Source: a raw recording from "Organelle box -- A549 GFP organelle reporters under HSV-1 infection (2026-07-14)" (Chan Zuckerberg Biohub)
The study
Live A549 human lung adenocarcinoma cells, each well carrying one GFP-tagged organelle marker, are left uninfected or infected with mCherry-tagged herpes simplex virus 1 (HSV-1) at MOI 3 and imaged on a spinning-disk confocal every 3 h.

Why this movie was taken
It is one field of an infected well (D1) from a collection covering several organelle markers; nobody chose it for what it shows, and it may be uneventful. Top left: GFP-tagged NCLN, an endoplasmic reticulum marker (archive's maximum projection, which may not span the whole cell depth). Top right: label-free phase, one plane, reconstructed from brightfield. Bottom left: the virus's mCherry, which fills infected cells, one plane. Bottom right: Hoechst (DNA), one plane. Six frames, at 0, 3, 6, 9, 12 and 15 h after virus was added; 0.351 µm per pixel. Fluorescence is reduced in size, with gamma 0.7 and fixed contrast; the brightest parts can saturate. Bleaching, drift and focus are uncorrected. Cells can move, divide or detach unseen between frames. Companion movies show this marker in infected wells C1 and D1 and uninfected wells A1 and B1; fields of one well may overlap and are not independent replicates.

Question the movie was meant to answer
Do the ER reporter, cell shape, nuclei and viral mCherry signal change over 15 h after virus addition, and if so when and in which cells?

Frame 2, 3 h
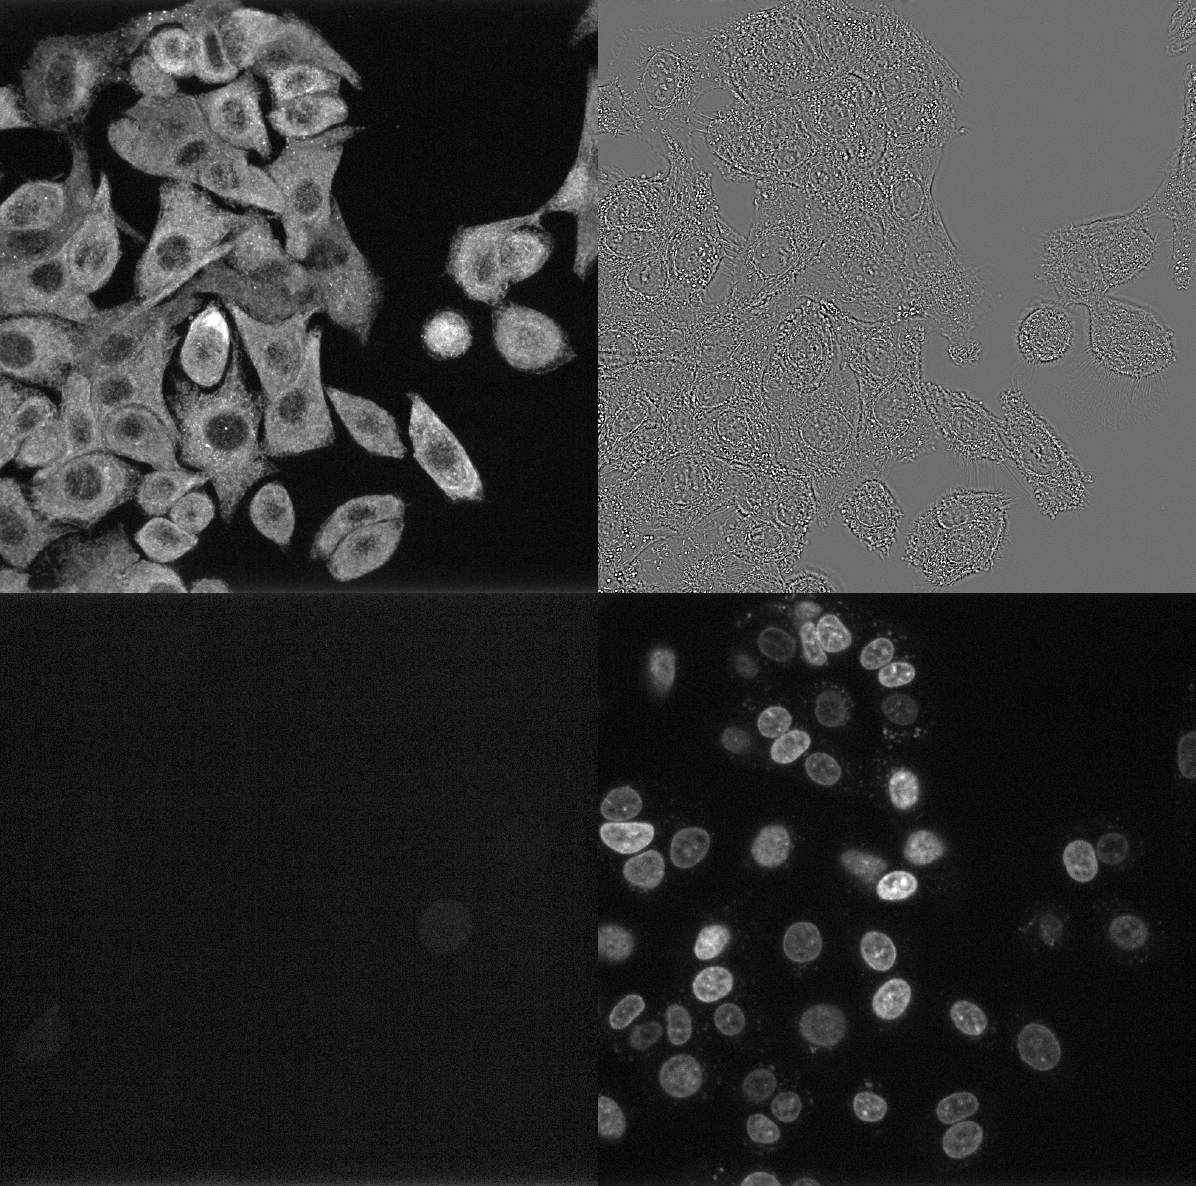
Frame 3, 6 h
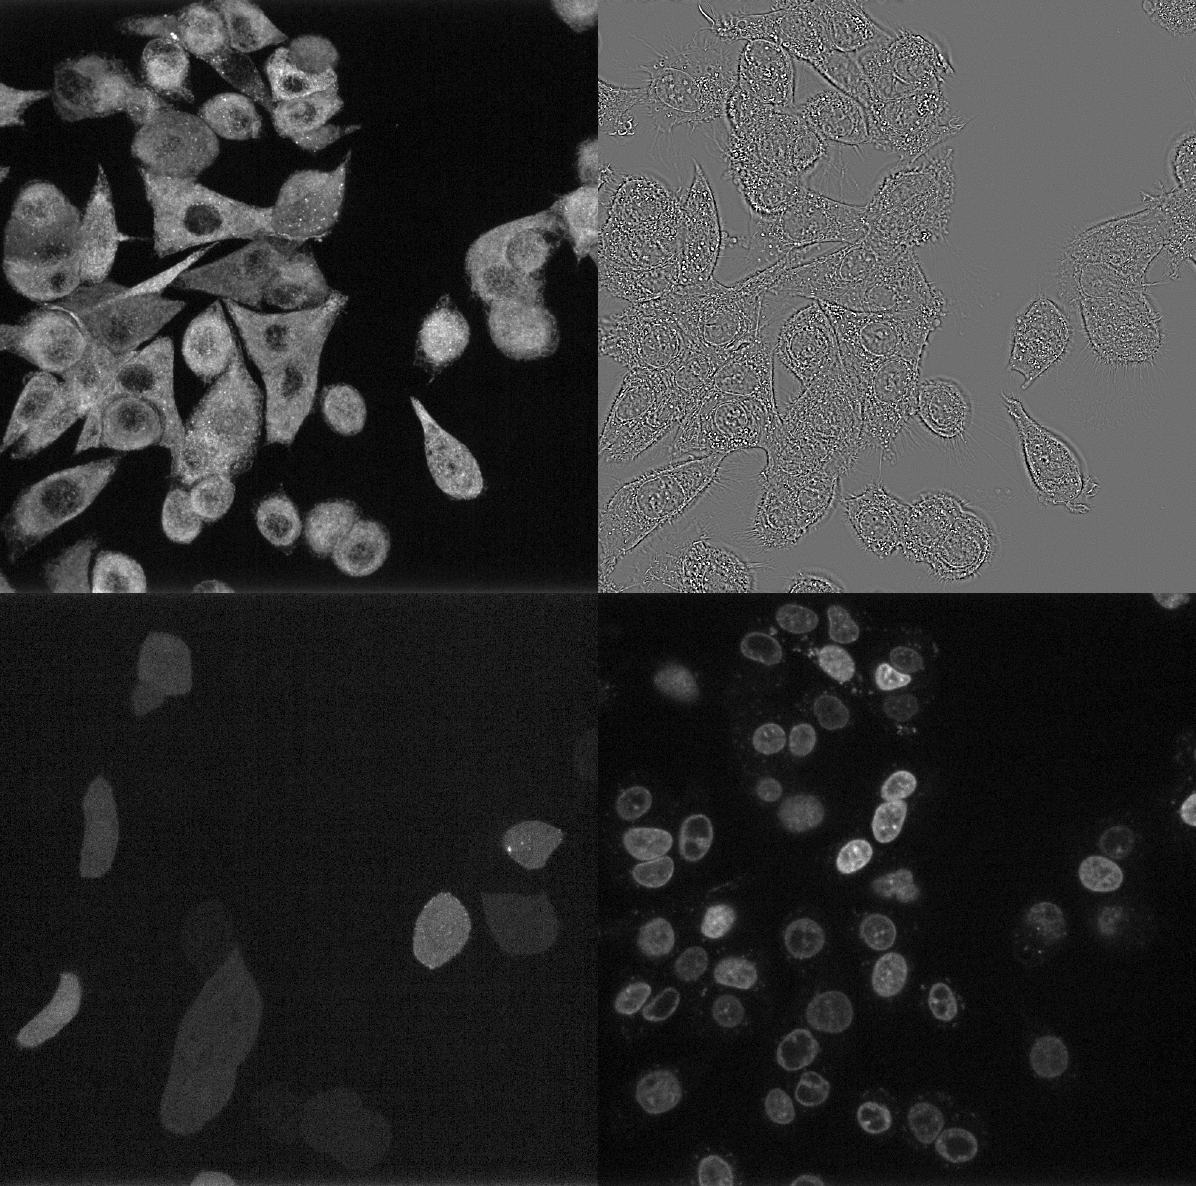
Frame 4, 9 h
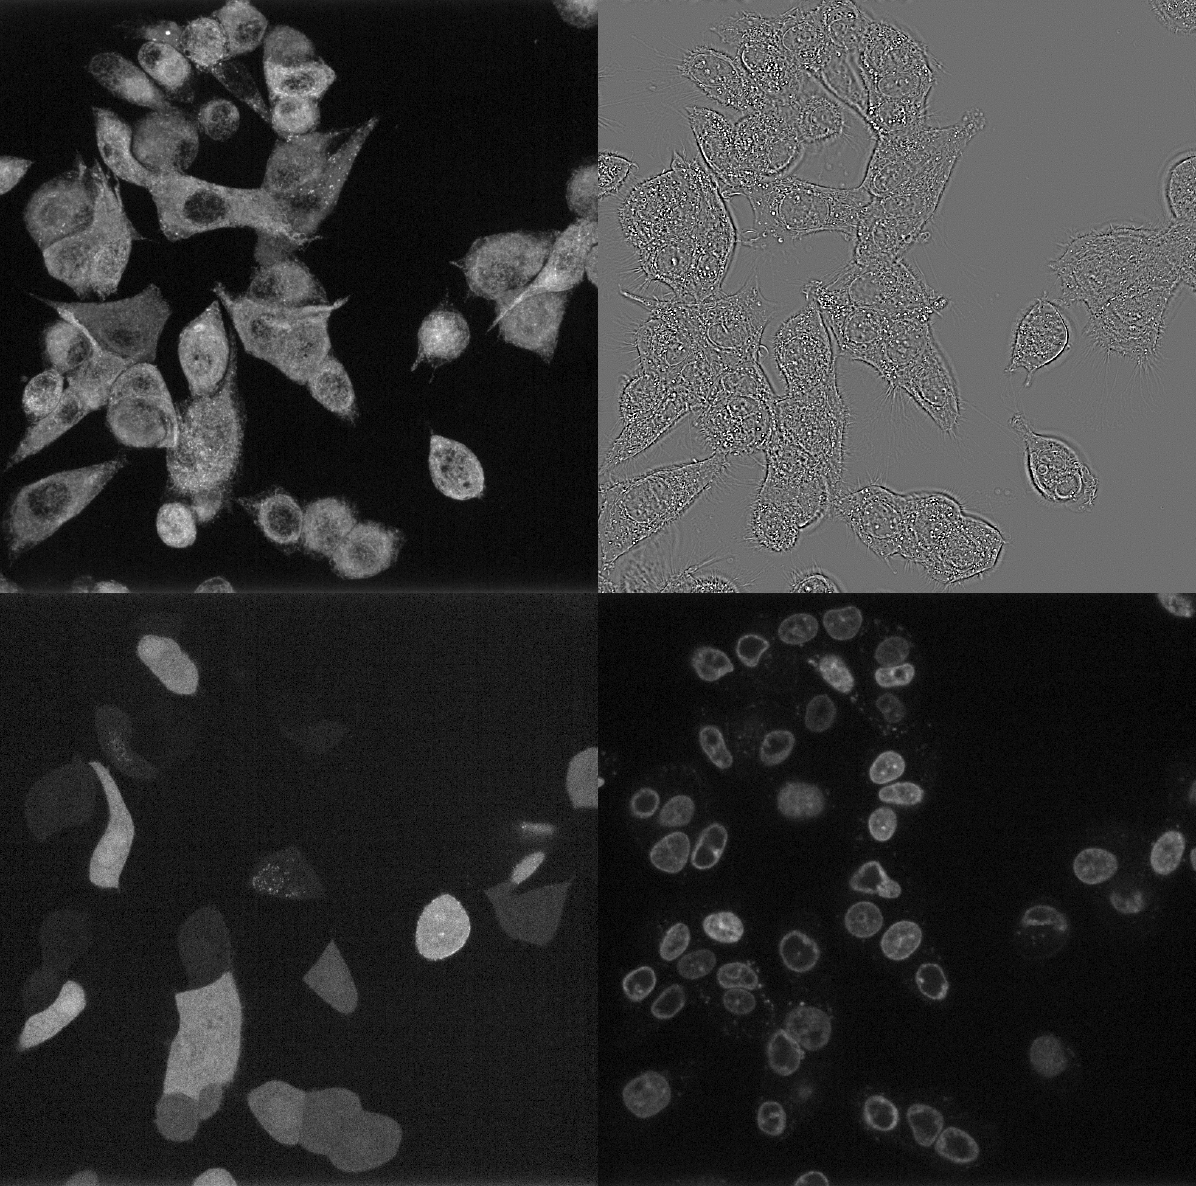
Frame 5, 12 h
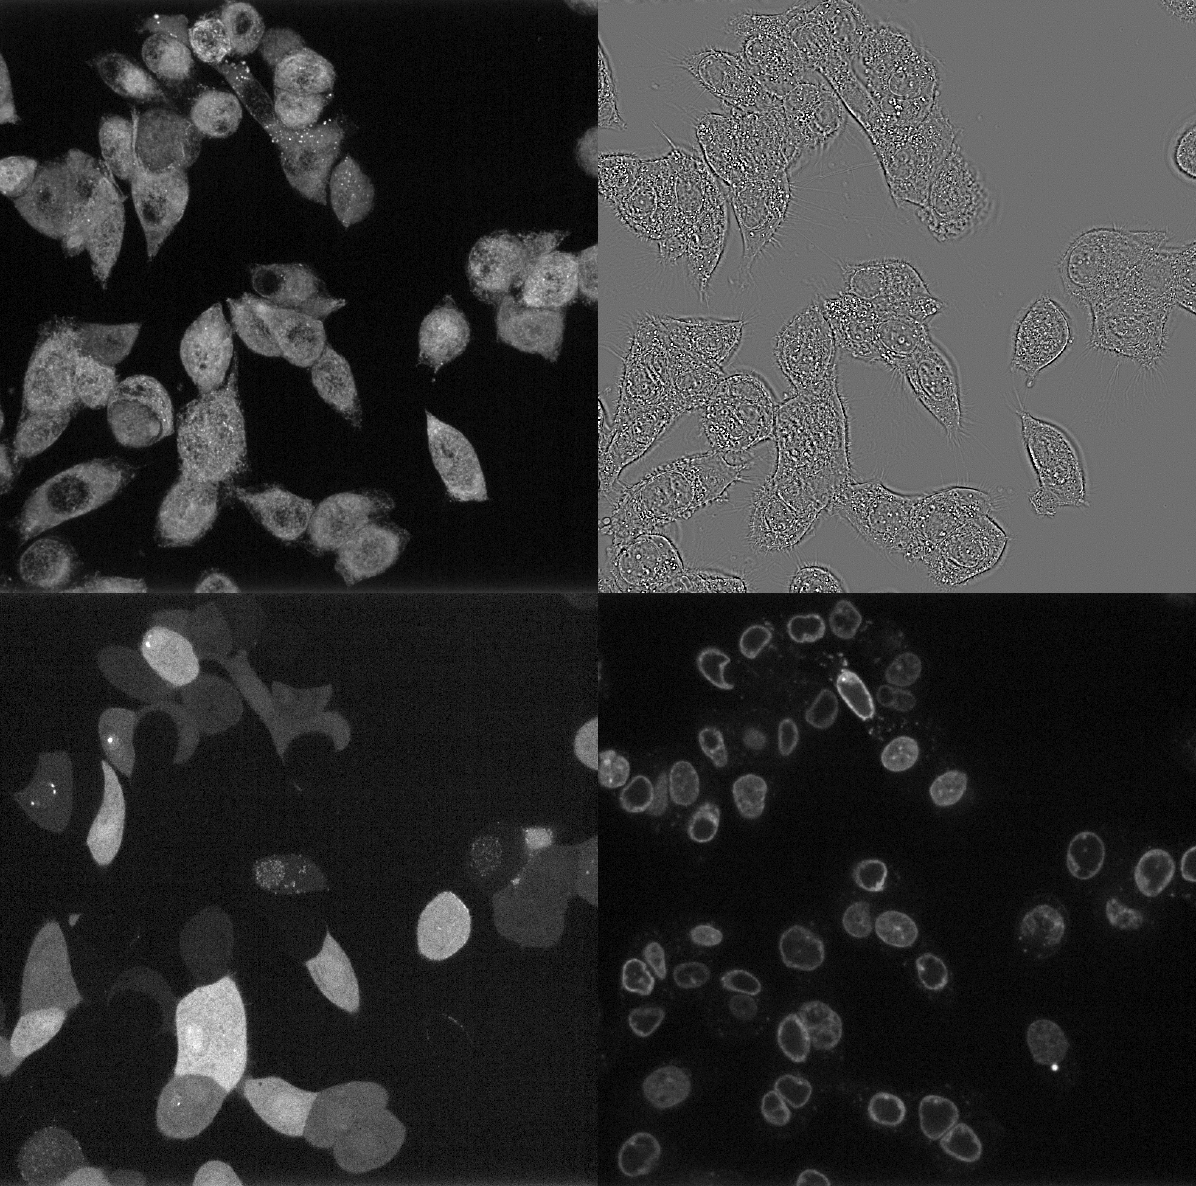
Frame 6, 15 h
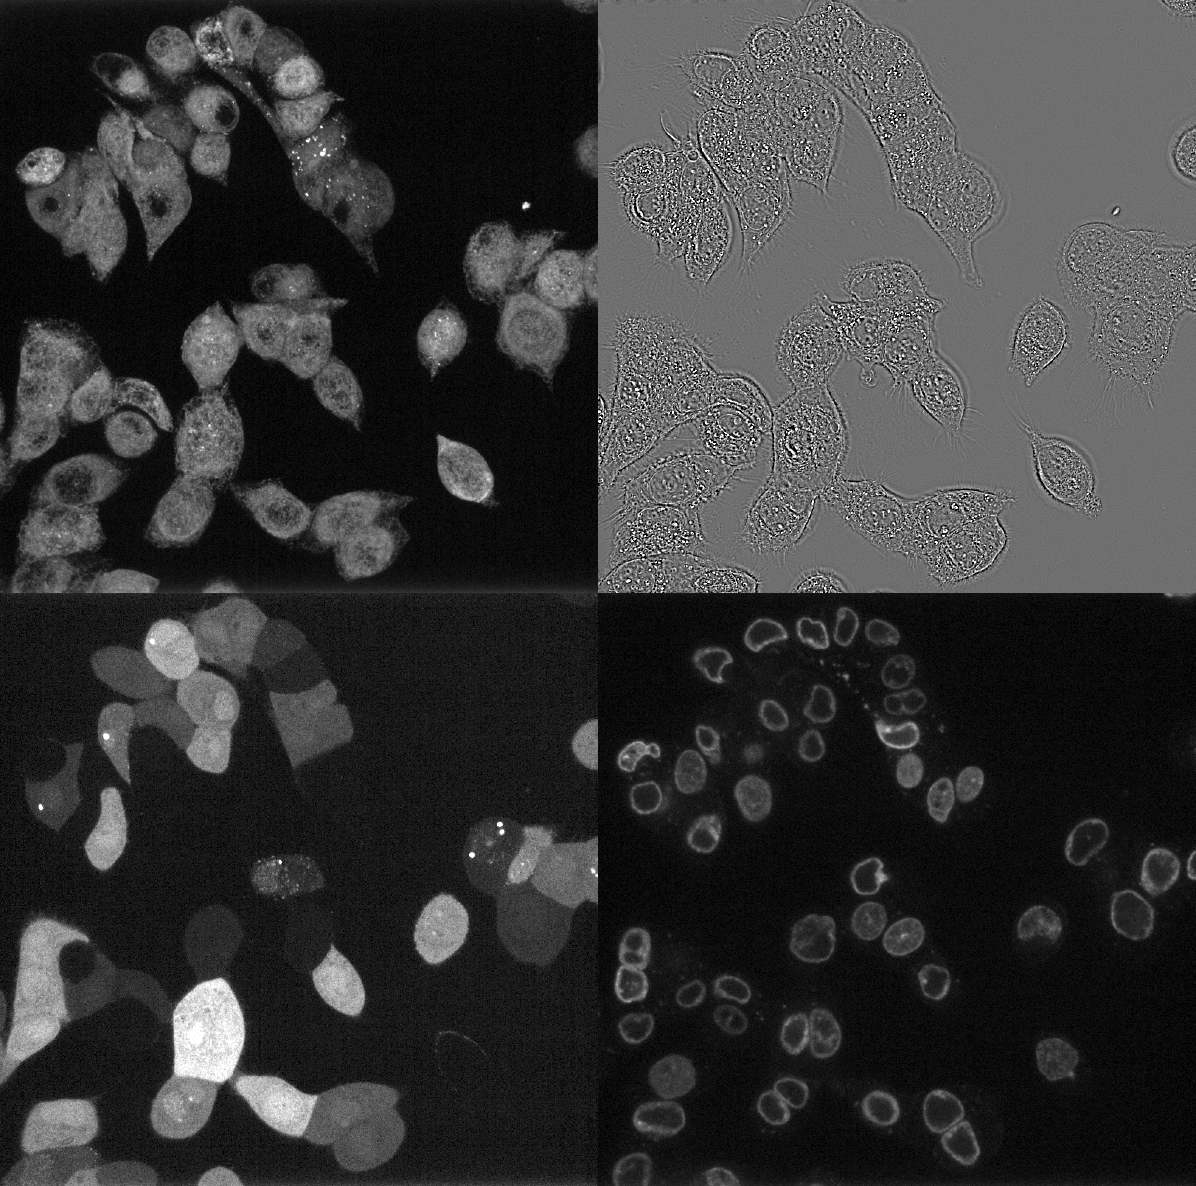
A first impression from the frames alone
Compact mCherry spots occur mainly in faint cells, while the brightest cells look diffuse. Seen: the mid-field and right-hand cells, and some at the upper left, carry bright spots on weak diffuse mCherry, whereas the brightest cells at the left and in the lower cluster look evenly filled. The mid-field cell stays faint for 6 h without becoming a bright diffuse cell. Inference: there may be two reporter states rather than one time course, such as tagged protein condensed in nuclear assemblies versus soluble protein, a blocked late stage, or a mixed virus stock. Established: fluorescent capsid-protein fusions can aggregate in nuclei, but this virus's tagged protein is not stated. Saturation and a single plane could hide spots in bright cells.

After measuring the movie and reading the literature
Viral red spots appear in brighter cells too
In cells infected with red-labelled herpes virus, compact red spots are real, but at the last time point 14 of 47 faint, 14 of 43 medium and 7 of 36 bright nuclei carried them, so spots are not confined to faint cells, although they stand out most there and weak spots in the brightest cells could not be seen.

Tests that this claim needs and that cannot be run come first: raw 16-bit intensities, mCherry stacks, capsid staining and a purified stock. Cause and identity of the spots are therefore untested.

The spots are real. The mid-field cell has 17-26 peaks per frame from 9 h, mainly over a nucleus with rim-like DNA stain, and stays faint to 15 h; the right-hand and upper-left cells carry large spots. Two uninfected fields never exceed a residual of 10.5, against 50-216 here.

The claimed restriction to faint cells fails on counts. At the last frame of four infected fields, 13 of 47 faint, 14 of 43 middle and 7 of 36 bright nuclei are spotted; a noise-only floor gives 16, 16 and 11. In the main movie alone it is 3/11, 4/12 and 2/12, too few to separate. Spots above 80 become commoner with brightness up to level 150.

Part of what the reader saw is right. Spot contrast relative to the diffuse signal falls with brightness: spots exceed it in 20/47, 10/43 and 0/36 nuclei, though noise and clipping bias this ratio. Injected spots as weak as the speckles are found in at least 84% of nuclei below level 30 and none above 60; above 150 no injected spot passes. Bright cells that look even may hide fine spots, so their evenness cannot be asserted.

The reader asked whether faint spotted cells regularly become bright. Some do: cells in D1-13, C1-9 and C1-7 gained strong diffuse signal while spotted. It is not regular. Of 22 linkable nuclei, 14 stayed at or below 45 and 4 passed 100, one of them a linking error. Nuclei ever spotted while faint reached 60 in 6 of 19 cases, against 33 of 60 never spotted (p=0.11; fold change p=0.053). Slower brightening in some spotted cells therefore remains open; two discrete states are not shown. Focus also matters: one C1-7 cell loses its spots as its nucleus leaves the plane.

Fluorescent VP26 HSV-1 is known to give speckled and aggregate-bearing nuclei in one culture (PMC3432071), and an HSV-2 version gives both punctate and structureless cells (PMC5977239). If the tag here is of that kind, which the record does not say, this is familiar heterogeneity seen through a brightness-dependent detection limit. The counts cover two wells, with overlapping fields possible, and extend no further.

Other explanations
1. Two discrete reporter states or a mixed stock: about 0.12. For: the mid-field cell and the C1-7 lower-left cell stay speckled with low diffuse signal for 6 and 12 h. Against: strong spots and strong diffuse signal coexist; spotted fraction has no step with brightness. A mixed stock needs a plaque-purified stock or sequencing: not possible here.
2. Slow or stalled infection in some spotted faint cells: about 0.3, compatible with the main explanation. For: 6/19 against 33/60 reaching d>60 (p=0.11), fold change p=0.053; per-interval x1.6 against x2.2, p=0.09. Against: the mid-field nucleus has rim-like Hoechst as in other infected cells; many unspotted cells also stay faint.
3. Noise, hot pixels or autofluorescent debris: below 0.03 as general cause; uninfected maximum 10.5 against 50-216.
4. Single-plane sampling. Seen to matter: C1-7 (262,450) loses its spots at 12 h exactly when its Hoechst nucleus leaves the plane. Adds false loss and gain of spots; its effect on the brightness relation cannot be measured without stacks.
5. Saturation and fixed contrast: no injected spot of any size up to 150 passes the main criterion above d 150. Part of the main explanation.

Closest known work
PMC3432071 (opened), the nearest: HSV-1 with fluorescent VP26. Nuclei classed none, single capsids, grainy or aggregate; one GFP-VP26 strain had aggregates in 25% of nuclei at 6 h and 70% at 10 h, depending on tag and cell type. Same: speckled nuclei and nuclei with large compact spots in one culture at similar hours. Differs: fixed Vero/RPE cells, known tag, no tracking, and no relation of spots to diffuse intensity in the passages read. Left as new: only a count of spots against diffuse brightness in live A549 cells, which shows no enrichment in faint cells.
PMC5977239 (opened): HSV-2 VP26-mNeonGreen; nuclear, punctate and membrane signal, occasionally whole rounded cells without distinct structure. Differs: HSV-2, Vero, no such time course.
PMC12716837 (opened): eYFP-VP26/gM-mCherry HSV-1; capsid clustering in mutants, a different question.
PMC6570482 (opened): single-cell HSV-1 heterogeneity, ICP4 diffuse then in compartments by stage; different protein.
PMC3116869 (abstract only): deliberate pseudorabies mixture with nuclear VP26-mRFP and a cell-filling reporter; illustrates the mixed-stock rival.
PMC8673650 (abstract only): capsid motion and marginalised chromatin.

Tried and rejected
The brightness-matched floor was taken from the spot values themselves and could flatten the trend by construction; I therefore added a floor from within-nucleus noise and a single-time-point count, one value per nucleus. Same conclusion. The first injection test used a stricter criterion than the counts and overstated masking at d 30-100; a check replaces it. Absolute threshold of 15 rejected: noise alone passes it in bright nuclei. Spot/d ratio reported but biased at both ends. Nearest-neighbour links at 3 h contain swaps: D1-13 (500,109) looked like faint-spotted to bright and was rejected by eye. A fixed-ROI panel of D1-13 at (275,290) was not used because the cell moved. Not run: z-stacks, staining, raw 16-bit contrast, purified stock (data not available).

